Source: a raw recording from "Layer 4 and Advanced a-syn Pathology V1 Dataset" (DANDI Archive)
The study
Alpha-synuclein preformed fibrils, which seed Lewy-like aggregates, were injected into mouse primary visual cortex (V1). Neuronal calcium was then imaged in vivo, in layer 4 at 3-6 months and in another mouse line at a later stage. This is one recording of many.

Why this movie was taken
It is a visual stimulation run in live Scnn1a-Cre:GCaMP8s mouse 1101, 5 months after injection; the file does not say whether this mouse got fibrils or was a control. The run is labelled DG, read as drifting gratings; stimulus times are not stored. Two-photon GCaMP8s, targeted mainly to layer 4 excitatory neurons, brightens when they fire and does not label aggregates. Left: fluorescence. Right: dF/F of the same field against each pixel's 30th percentile in the clip, black 0% to white +92%; fine speckle is noise, embossed edges are tissue motion. The clip covers 59.6 s of a longer run (raw frames 766-1365 of 1500, 10 Hz), 4 averaged per frame, 0.4 s apart, so faster events are blurred. Frames were rigidly aligned and smoothed; bleaching was not corrected. Contrast is fixed within this movie. Scale not recorded; the view may be rotated or mirrored.

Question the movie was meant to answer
Which labelled cells change in brightness during the run, when, how strongly, and are changes shared between cells?

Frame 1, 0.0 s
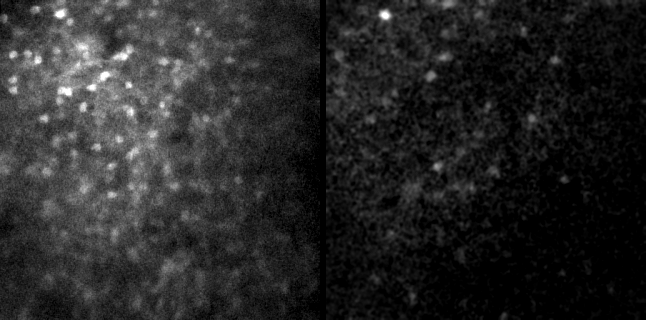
These are mainly layer 4 excitatory neurons of the visual cortex, the principal target of visual input from the thalamus. Thalamic and recurrent cortical synapses depolarize them, and when they fire, calcium enters through voltage-gated channels and binds GCaMP8s, so each cell body brightens and then dims as calcium is pumped out and buffered. In V1 generally, cells prefer particular grating orientations and directions, so drifting gratings should recruit changing subsets, on top of shared shifts from arousal or running. Aggregated alpha-synuclein could disturb synapses or excitability, but this mouse's treatment is unknown, and one run cannot show such an effect.

At the start, activity is sparse. One neuron among the densely labelled cells is strongly above its own baseline, near the top of the dF/F scale, while a few scattered neurons are modestly raised, including several in the close-up. Many somata that are bright in raw fluorescence barely register in dF/F, so their brightness probably reflects indicator expression, depth or resting calcium rather than current firing. A faint, diffuse rise below the active cells in the close-up may be neuropil or out-of-focus cells. The sparsely labelled side is quiet, though weak signal there limits detection. Whether a grating is on is unknown.

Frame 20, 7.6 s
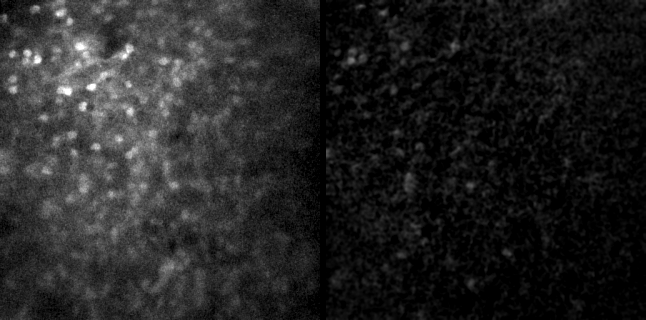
The population passes activity between small groups of neurons and then quiets. The strongly active neuron from the start stays high through 4.0 s, drops steeply by 4.4 s and has faded by 5.2 s. GCaMP8s typically decays within about a second, so this neuron probably kept firing repeatedly and then stopped.

Around 2.4 s two other neurons in the densely labelled area brighten sharply, with short processes visible and a diffuse rise in the surrounding neuropil. That haze is gone by 4 s while the two somata are still dimming, so it probably reflects a brief, local burst of dendritic and axonal activity. By 6.4 s a different set is raised, mostly modestly, with one soma near +70% in a tight cluster next to one of those cells; it fluctuates and is weaker by 7.6 s. Such turnover fits changing stimulus drive or spontaneous activity.

At 5.2 s almost the whole field falls below baseline. That baseline is a low percentile rather than rest, so the fall need not mean silencing. From 4.0 s the diffuse tissue loses about 18% of its fluorescence, but the extra brightness of steadily lit somata only about 11%. A field-wide light change should scale both alike, so ebbing calcium in the neuropil is likelier, with some shared dimming possible.

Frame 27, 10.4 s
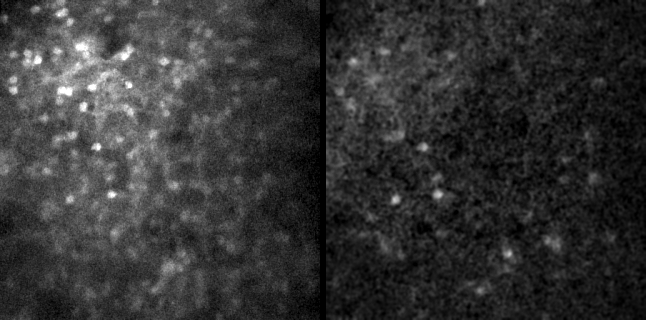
A new subset of neurons is recruited one after another, ending with several active together. Two neurons in the sparser tissue rise weakly at about 8 s. By 8.4 s a third, at the lower edge of the densely labelled area, brightens; it dims somewhat by 9.2 s and is stronger again at 10.4 s. Staying up for about 2 s probably reflects repeated spiking. Between 10.0 and 10.4 s two neighbours of that cell and others farther away join or strengthen, which fits shared visual or recurrent input, though a grating onset cannot be confirmed.

Diffuse signal also rises, most clearly at 10.4 s among the densely labelled cells. Nearly the whole field falls below baseline at 8.8 and 9.6 s, then jumps up by 10.0 s, when the diffuse tissue gains about three times as much, relative to its level, as the extra brightness of steadily lit somata. From 10.0 to 10.4 s the pattern of those somata hardly changes. Active neuropil is therefore the likelier source, and somata that look blurred at 10.4 s are probably veiled by it rather than out of focus. The sharply contrasted somata remain the safer evidence of individual firing, especially the one that persists through the dips.

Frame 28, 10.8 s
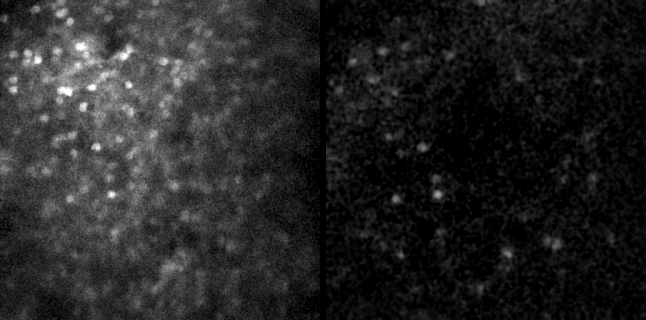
The co-active group keeps firing, or at least keeps its calcium high, while the diffuse signal around it disappears within 0.4 s. The neuron that has been raised since 8.4 s, its neighbours at the lower edge of the densely labelled area and two active spots in the sparser tissue are all still clearly above baseline, though most are dimmer, some by about a third. Some of that dimming comes from losing the haze over them, so it need not all mean less spiking.

Among the densely labelled cells, several somata now stand out modestly where there was haze, and a broad smear has shrunk to a compact spot. The diffuse tissue dims by about 10%, while steadily lit somata keep almost all of their extra brightness and their relative pattern. They therefore look sharper because the veil has lifted, not because the tissue came back into focus. A short-lived rise of calcium in dendrites and axons best explains that veil, and its end by 10.8 s shows that the shared drive to the neuropil was briefer than the somatic calcium signal. Shared recruitment still rests most safely on the few somata that persisted through it.

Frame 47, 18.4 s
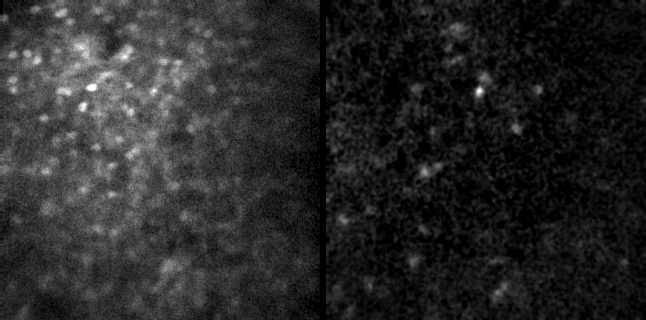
The shared episode ends, and activity moves to other neurons. By 12.0 s most of the co-active group has faded, but the neuron at the lower edge of the dense area, raised since 8.4 s, stays up while dimming and is still detectable at 14.4 s. About 6 s above baseline outlasts typical GCaMP8s decay, so it probably kept spiking at a falling rate. It stands out even at 13.2 s, when nearly the whole field drops below baseline.

In the sparser tissue one neuron flashes at 12.4 s and fades within about a second, as a single short burst would. Another is raised at 14.4 s and fades through 17.2 s. Others follow, and at 18.4 s one that was weakly raised at 16.0 and 17.2 s becomes the strongest, with a neighbour also up. In a close pair nearby, the more active member switches between 17.2 and 18.4 s.

From about 16 s, however, many steadily lit somata across the dense area begin to lose contrast together while a few others come into view, and the changed pattern persists through 18.4 s. A small change of imaging depth explains this most simply, so part of the later recruitment may be cells entering the plane. A shared fall in resting calcium is a less likely alternative.

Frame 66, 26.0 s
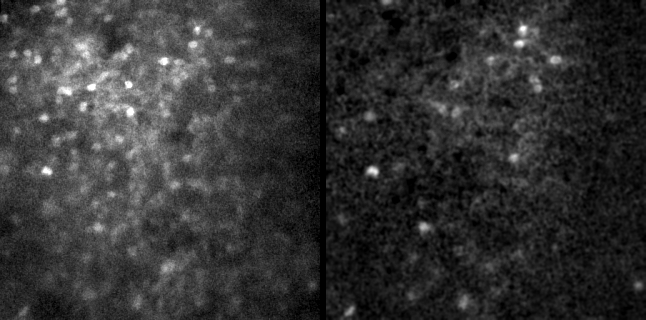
Activity passes through overlapping sets of neurons, then a new group appears abruptly. The strongest neuron from 18.4 s stays high through 20.0 s; a second nearby jumps by 19.2 s, near the top of the scale, and a third rises moderately. All three stand out while much of the field drops below baseline. The second stays high past 20.8 s, then fades as an adjacent soma joins it, moderately, between 21.6 and 24.0 s.

Elsewhere, one neuron climbs to a peak near 22.4 s and declines slowly, probably with sustained firing. Another jumps within 0.4 s at 21.6 s, sinks by 22.8 s and rises again from 23.6 to 24.8 s, which fits two bursts; it is still high at 26.0 s.

The altered depth suggested earlier persists until about 25 s: roughly two in five steadily lit somata are more than 15% dimmer than at other times. It may have brought some of these neurons into view, but their separate onsets, peaks and declines still favour real firing.

At 26.0 s several somata at the edge of the dense area rise together within 0.4 s, amid diffuse signal, just as the earlier soma pattern partly returns. The brightest pair reaches about three times its brightness above the surroundings before the shift, more than refocusing alone explains. A movement or arousal event could underlie both.

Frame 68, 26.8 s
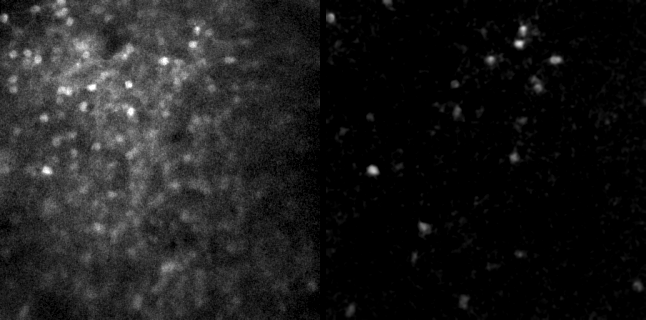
The group of neurons recruited by 26.0 s stays active together. The bright neighbouring pair and several nearby somata at the edge of the dense area remain clearly above baseline through 26.8 s, even as the field around them falls below it. A displacement artifact should not leave so many compact cell bodies raised well above their earlier level, so shared visual, recurrent or arousal drive is more likely, though no stimulus time can confirm it.

The haze fades over 0.8 s while these somata hold. The drop includes sparsely labelled tissue and takes about 17% from the diffuse signal, but only about 6% from the extra brightness of steadily lit somata. A dimmer field would take the same share from both, so a brief, widespread neuropil response that ends before the somatic calcium clears is the better reading. A smear within the dense area largely disappears, making it weak evidence of firing by a single cell.

The neuron with two bursts since 21.6 s is still strong, consistent with continued spiking. Other cells dim modestly, partly because the neuropil signal over them has gone.

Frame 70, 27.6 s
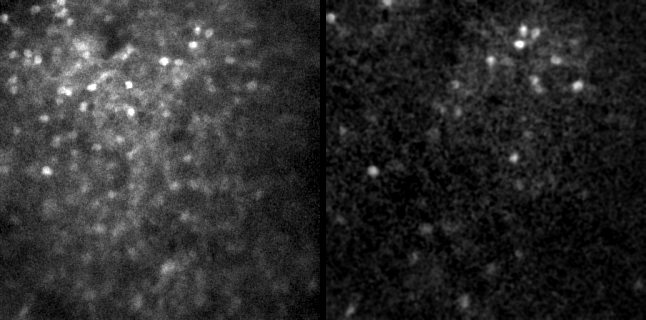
The active group gains members while some of its earlier neurons wane. Between 27.2 and 27.6 s a neuron on the sparser side of the group goes from barely detectable to one of the strongest in the area, rising from about +12% to +70%. A soma beside the persistent bright pair and another near the group's sparser edge also rise clearly within the same 0.4 s. All appear as compact cell bodies, so bursts of spikes with rapid calcium entry are likely.

Nearly the whole field, sparsely labelled tissue included, brightens over the same 0.8 s, probably with renewed neuropil activity, so small rises in other cells may be borrowed from it. The pair's rise is more than that, because its brightness above the adjacent tissue also grows, by roughly a fifth to a quarter. Against the trend, a neuron farther away that peaked near 22 s keeps fading, probably because its firing has slowed and calcium is clearing.

These differences suggest neurons join and leave shared activity individually, as differing tuning or synaptic drive could produce. The long-active neuron at the far side of the dense area remains high.

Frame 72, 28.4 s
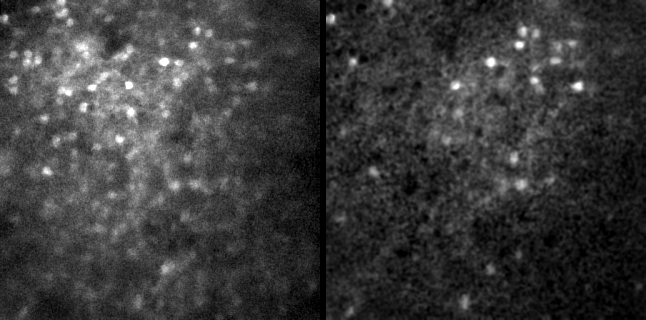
Activity spreads into the densely labelled area while the bright pair largely holds. Two somata near the pair, both already weakly to moderately raised, climb to among the strongest in the field. One roughly doubles between 28.0 and 28.4 s, and the other climbs steadily from 27.2 s, which fits fresh bursts of spikes added to ongoing firing. The neuron recruited at 27.2-27.6 s stays high, so its rise was more than a passing change. The pair and the long-active neuron on the far side lose only about a tenth of their brightness above the surrounding tissue, so their spiking has at most begun to slow.

Diffuse signal also rises, most among the dense cells and least in the lower, sparser tissue. Active neuropil could produce that local pattern. Steadily lit somata gain a smaller share than the tissue around them since 26.8 s, which a plain change in light level would not give. A small focus change may contribute as well: one soma brightens sharply in raw fluorescence yet barely exceeds its baseline, as if returning to view. A neuron at the lower edge emerges from a smear into a compact soma, so its recruitment is uncertain.

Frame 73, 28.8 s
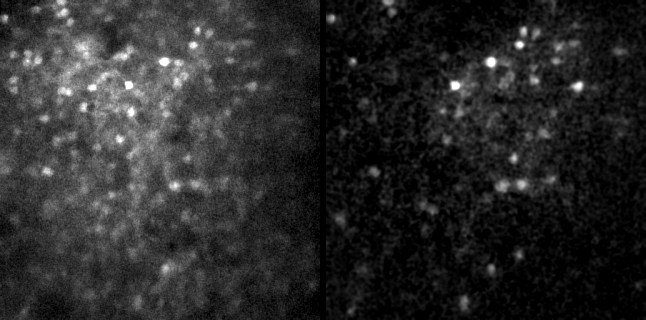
The two neurons recruited in the densely labelled area keep firing, and the rise is better supported as neural. One brightens further over 0.4 s and the other holds near the top of the scale, while nearly the whole field, sparsely labelled tissue included, falls toward or below baseline. A shared loss would dim them too, so further spikes have probably added calcium at least as fast as it clears.

Most of the diffuse signal among the dense cells disappears with that drop. The diffuse tissue loses about 10%, the extra brightness of steadily lit somata only about 4%, and their pattern barely changes, so the haze was probably a brief rise of calcium in the neuropil rather than a change of light or focus. A faint remnant persists beside and below one of the two somata, and could be its local dendrites and axons or out-of-focus cells.

The lower-edge neuron whose recruitment was uncertain holds its signal as a compact soma, and a neighbour rises beside it, so firing there is now more likely. The neuron recruited at 27.2-27.6 s stays strong, while several cells near it and the long-active far-side neuron dim, partly through the lost haze.

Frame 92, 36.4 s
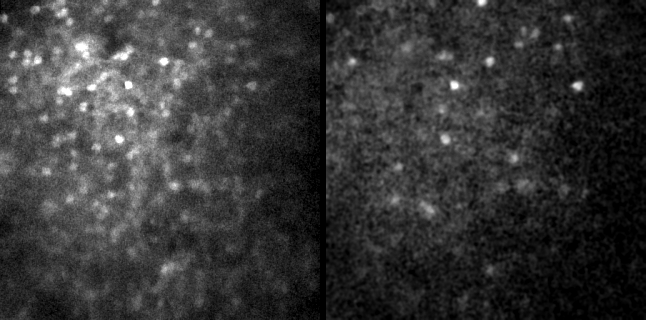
The shared episode winds down unevenly, with three neurons lasting longest. The earlier bright pair and its neighbours fade mostly by 32.8 s, and the lower-edge cells weaken, even though the field is brighter then than at 30.0 or 31.2 s, so their firing probably did slow.

Other dense-area neurons fire briefly meanwhile: one on the far side at 30.4 s, and two near the centre that jump together at 32.0 s.

The two neurons recruited in the dense area diverge. One stays strong through 31.2 s, falls to about a third of its peak by 32.8 s and again at 34.4 s, with a partial rebound between, then recovers to strong by 36.4 s. Such dips and recoveries suggest separate bursts. The other declines more gradually and, after a brief rise at 35.2 s, is dimmer at 36.4 s. The neuron recruited at 27.2-27.6 s sags to about half by 34.4 s and recovers fully by 35.6 s.

At 36.4 s one of the two neurons that fired at 32.0 s brightens clearly again, probably through new spiking. Diffuse signal rises from 35.2 s, first even in sparse tissue; by 36.4 s it has ebbed there and favours the dense side, so it is probably neuropil activity rather than a field-wide light change.

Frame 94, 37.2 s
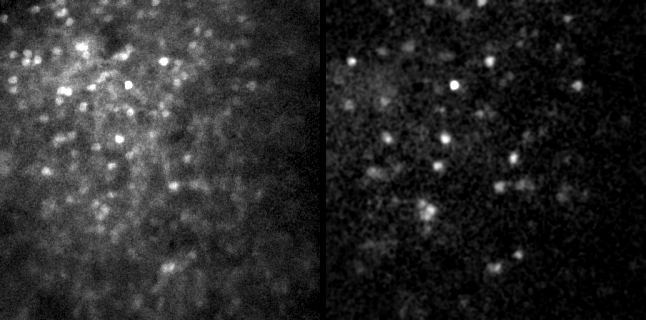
A broad set of neurons becomes active together, the most widespread co-activation in several seconds. Within 0.4 s, a tight cluster at the lower edge of the densely labelled area rises sharply, two dense-area neurons already raised at 36.4 s strengthen, and weak or undetected somata appear between them, along the sparser border and, more weakly, in the sparse tissue below. Most hold at 37.2 s while nearly the whole field falls below baseline. That supports near-synchronous spiking, probably from shared visual, recurrent or arousal drive, though stimulus onset is unknown.

Diffuse signal among the dense cells peaks at 36.8 s with this burst, then mostly disappears. The drop takes about 14% from the diffuse tissue but only about 4% from the extra brightness of steadily lit somata, so it is best read as a brief neuropil response to the same drive, shorter than the somatic signal. A small focus shift may exaggerate some recruitment, because several of these cells also sharpen in raw fluorescence while a few others fade.

Participation is selective: one sparse-side neuron that was strong at 36.4 s gains nothing at 36.8 s as others rise, and is weaker by 37.2 s, so its firing has probably slowed.

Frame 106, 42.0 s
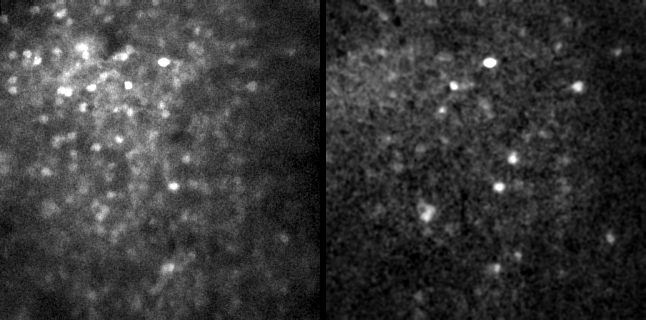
The broad co-activation winds down over about 3 s, then a smaller, partly overlapping set of neurons fires. Most dense-area somata weaken by 38.0-38.4 s and rebound only partly when the field brightens at 38.8 s, so their spiking probably slowed. The brightest of them fades gradually through 40.4 s, while the lower-edge cluster stays raised throughout, consistent with repeated firing. One neuron deep in the sparse tissue instead jumps at 38.8 s, stays up until about 40.8 s, then wanes.

Between 40.4 and 41.2 s, a neuron at the upper border of the dense area jumps from weak to the strongest in view, and one along the sparser border rises sharply. Both hold at 42.0 s, as others on the sparse side join and the earlier brightest dense-area neuron recovers, suggesting new bursts under partly shared drive. Many earlier participants stay weak, so recruitment is selective.

Diffuse signal also rises, by about 11% from 40.4 to 42.0 s and strongest among the dense cells, while steadily lit somata gain almost nothing above it. Added light from the neuropil fits that better than a brighter field. Embossed edges also appear, a sign of slight tissue movement, so smaller rises in single cells are uncertain.

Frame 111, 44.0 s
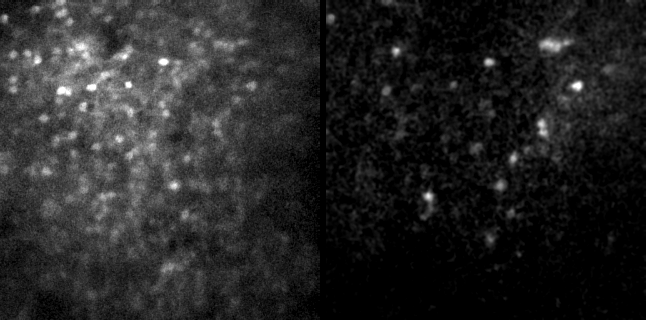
The neurons recruited near 41 s mostly wane, and a new set appears along the sparser side. One border neuron drops by 42.4 s and a dense-area neuron by 43.2 s, before the main field-wide fall, so their spiking probably slowed. The strongest neuron, at the upper border of the dense area, holds to 42.8 s, then declines, partly with that fall. A sparse-side neuron instead stays high throughout, consistent with continued firing.

From 43.2 s, a close pair and an elongated patch, perhaps adjoining somata or a cell with its process, emerge on the sparse side. Both are still strong at 44.0 s as the field falls below baseline, which favours rising calcium. However, they also newly appear in raw fluorescence, just as other somata fade and the lower-edge cluster becomes a compact spot slightly displaced from before. The pattern of steadily lit somata changes more than usual at 42.8-43.2 s, so a small depth shift has probably swapped some cells into view, leaving this recruitment uncertain.

The later fall is different: from 42.8 to 44.0 s the diffuse tissue loses about 13% while steadily lit somata keep their extra brightness on average, so it is mostly an ebb of neuropil signal.

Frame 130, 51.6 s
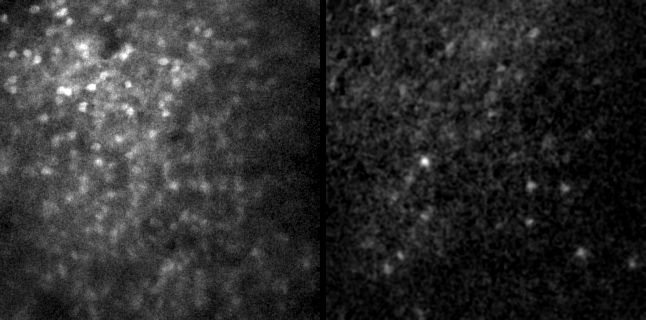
Activity narrows to a few neurons, then passes to a largely different set. By 44.8 s a border neuron that was moderately raised becomes the strongest, and a dense-area neuron jumps from undetected to about +90%; both stay high at 45.2 s while nearly the whole field falls far below baseline. New spiking best explains rises that run against the field. The border neuron is weak by 48.0 s although the field has recovered, so its firing probably slowed; the dense-area neuron brightens again from 46.8 s, a probable second burst. The close pair and elongated patch from 43 s fade by 45-46 s and do not return. Their firing may have ended or they may have left focus, so that recruitment stays uncertain.

A sparse-side neuron rises at 47.2 s and a lower member of the lower-edge cluster by 48.4 s. Both hold at 49.2 s through another field-wide dip, which supports real firing. By 50.4 s a previously weak or undetected neuron just above the cluster becomes the strongest in view, with several sparse-side cells. It and some of those cells hold at 51.6 s, suggesting repeated spiking under partly shared drive, although weaker rises coincide with a field-wide brightening that probably includes neuropil. The faint haze now in the dense area could be neuropil too, but it is weak.

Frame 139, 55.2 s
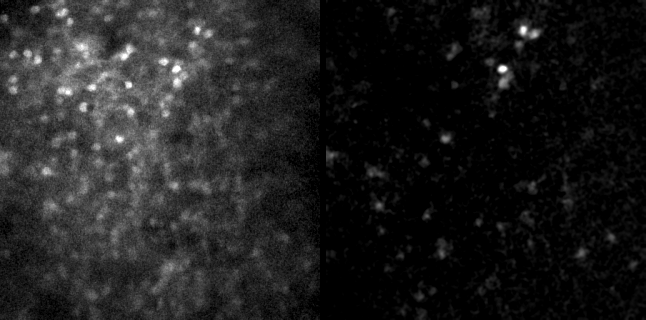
Firing passes from the neuron above the lower-edge cluster to one deeper in the dense area, then concentrates in neighbouring somata at the dense area's upper border. The first neuron dims steadily from 52.0 s and is at about half its dF/F peak by 52.8 s, as most earlier sparse-side partners fade. The second is by then among the strongest in view, then declines over about 2.5 s, longer than a single GCaMP8s decay, so some spiking probably continued. Steadily lit somata keep their pattern through this handover, so it is more likely a change in firing than in focus.

In a close pair at the upper border, one member peaks at 52.4 s and slackens as the other rises steeply by 54.0 s; both are high together at 54.4 s. A second nearby pair is raised weakly from 52.8 s, and one member jumps at 54.4 s. Both pairs stay raised at 55.2 s while nearly the whole field falls far below baseline, which favours real firing, perhaps from shared local or visual input. The surrounding haze mostly vanishes with that fall, which takes about twice as large a share from the diffuse tissue as from the extra brightness of steady somata, so much of it was probably neuropil.

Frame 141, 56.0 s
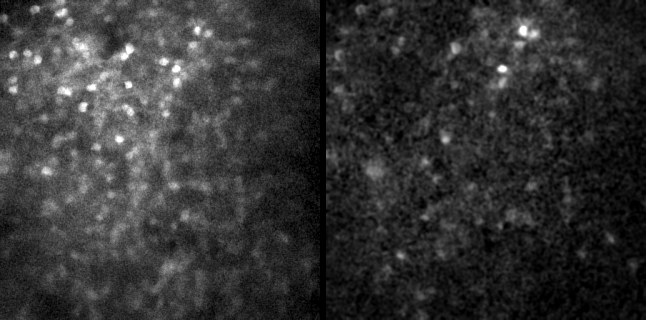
The two pairs at the dense area's upper border keep their calcium high, while the rest of the population shows little new firing. The stronger member of each pair stays near the top of the dF/F scale throughout, about 1.6 s after the second pair's jump, which probably reflects continued spiking. Their partners stay moderately raised and keep their brightness above the adjacent tissue. A third soma beside the upper pair gains a little.

The rise across the field, weaker in the sparse tissue, is not recruitment of cells. The diffuse tissue gains about 17% and the extra brightness of steadily lit somata about 6%, so returning neuropil signal is a better reading than a light change. Opposite changes are the more informative: two sparse-tissue neurons raised at 55.2 and 55.6 s fade by 56.0 s, probably as calcium clears, though a small depth shift could contribute. Another sparse-tissue neuron emerges from 55.6 s and stands out compactly at 56.0 s, plausibly a small burst. A dense-area neuron also strengthens, in raw fluorescence as well as dF/F, which fits some added firing or a slight refocus.

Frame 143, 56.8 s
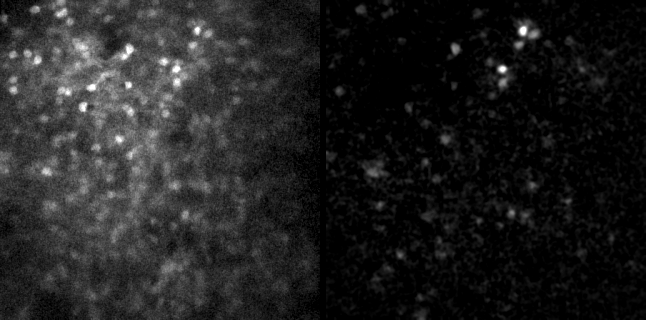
The two pairs at the dense area's upper border keep their calcium high, and little else is recruited. Their stronger members stay near the top of the dF/F scale while nearly the whole field falls below baseline by 56.8 s. For the lower pair this is now about 2.4 s after its jump, longer than typical GCaMP8s decay, so repeated spiking probably continues. Its weaker partner also stays moderately raised through the fall.

A third soma beside the upper pair becomes clearer at 56.4 s and persists, probably through some added firing. The neighbouring dense-area neuron also peaks at 56.4 s and remains raised, making real activity there more likely.

The small sparse-tissue signal seen at 56.0 s weakens by 56.4 s, so any burst was brief. A compact sparse-side soma replaces a diffuse patch, but it also sharpens in raw fluorescence as another soma blurs, so a small depth shift could explain it. The shared fall takes about 13% from the diffuse tissue and about 5% from the extra brightness of steadily lit somata, so it is probably the neuropil signal ebbing, not neurons being silenced below rest.

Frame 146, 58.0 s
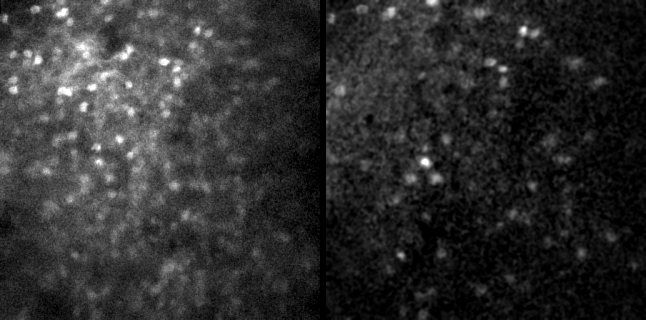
Firing shifts from the dense area's upper border to three neighbouring neurons near its lower edge. The central one sits where the strongest neuron was at 50.4-51.6 s, above the cluster that was active near 37 s. Between 57.2 and 57.6 s all three rise together; by 58.0 s the central one is among the strongest in view and its two flanking neighbours are moderately raised. The central neuron goes from about +20% to near +80% within 0.4 s, and near-synchronous spiking under shared visual or recurrent input is plausible. It also stands out newly in raw fluorescence, as expected of a firing cell, though a small depth change cannot be excluded.

At the upper border, the lower pair's stronger member and the third soma beside the upper pair fade while the field brightens, and the neighbouring dense-area neuron stays below its recent peak, so their firing has probably slowed. The upper pair's stronger member stays high. A soma beside the lower pair strengthens at 58.0 s.

The field recovers from its low at 57.2 s everywhere by 57.6 s. By 58.0 s the sparse tissue has fallen back, while the haze on the dense side keeps growing. A local rise of this kind points to active neuropil rather than a change of light.

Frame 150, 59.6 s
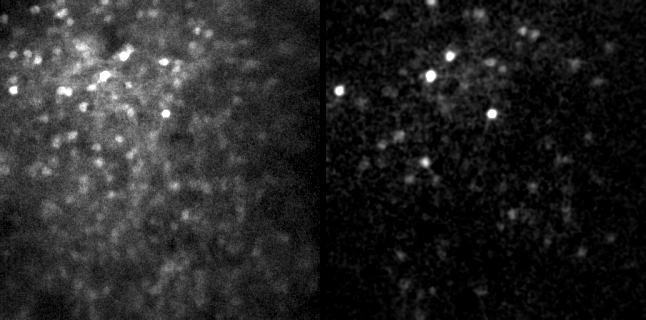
Four neurons fire strongly in quick succession, among the clearest responses of the clip. One on the dense area's far side, already raised at 58.0 s, jumps by 58.4 s; a central dense-area neuron and one at the sparser border follow by 58.8 s, and a fourth near the central one climbs between 58.8 and 59.2 s. All brighten in raw fluorescence too, and hold near or at the top of the dF/F scale while most of the field falls below its 58.0 s level, so bursts of spikes are much likelier than an optical change. A thin process extends from the border neuron, probably a dendrite filling with calcium. The staggered onsets could reflect differing tuning or recurrent drive, but no stimulus time can test this.

The upper-border pairs wane, probably as spiking slows, although the shared fall contributes. In the trio near the lower edge the flanking somata fade while the central one persists, dimmer, making its recruitment at 58.0 s more credible. Local haze among the dense cells rises again around 58.8-59.2 s, with almost none in the sparse tissue, so it probably includes neuropil around the firing cells.

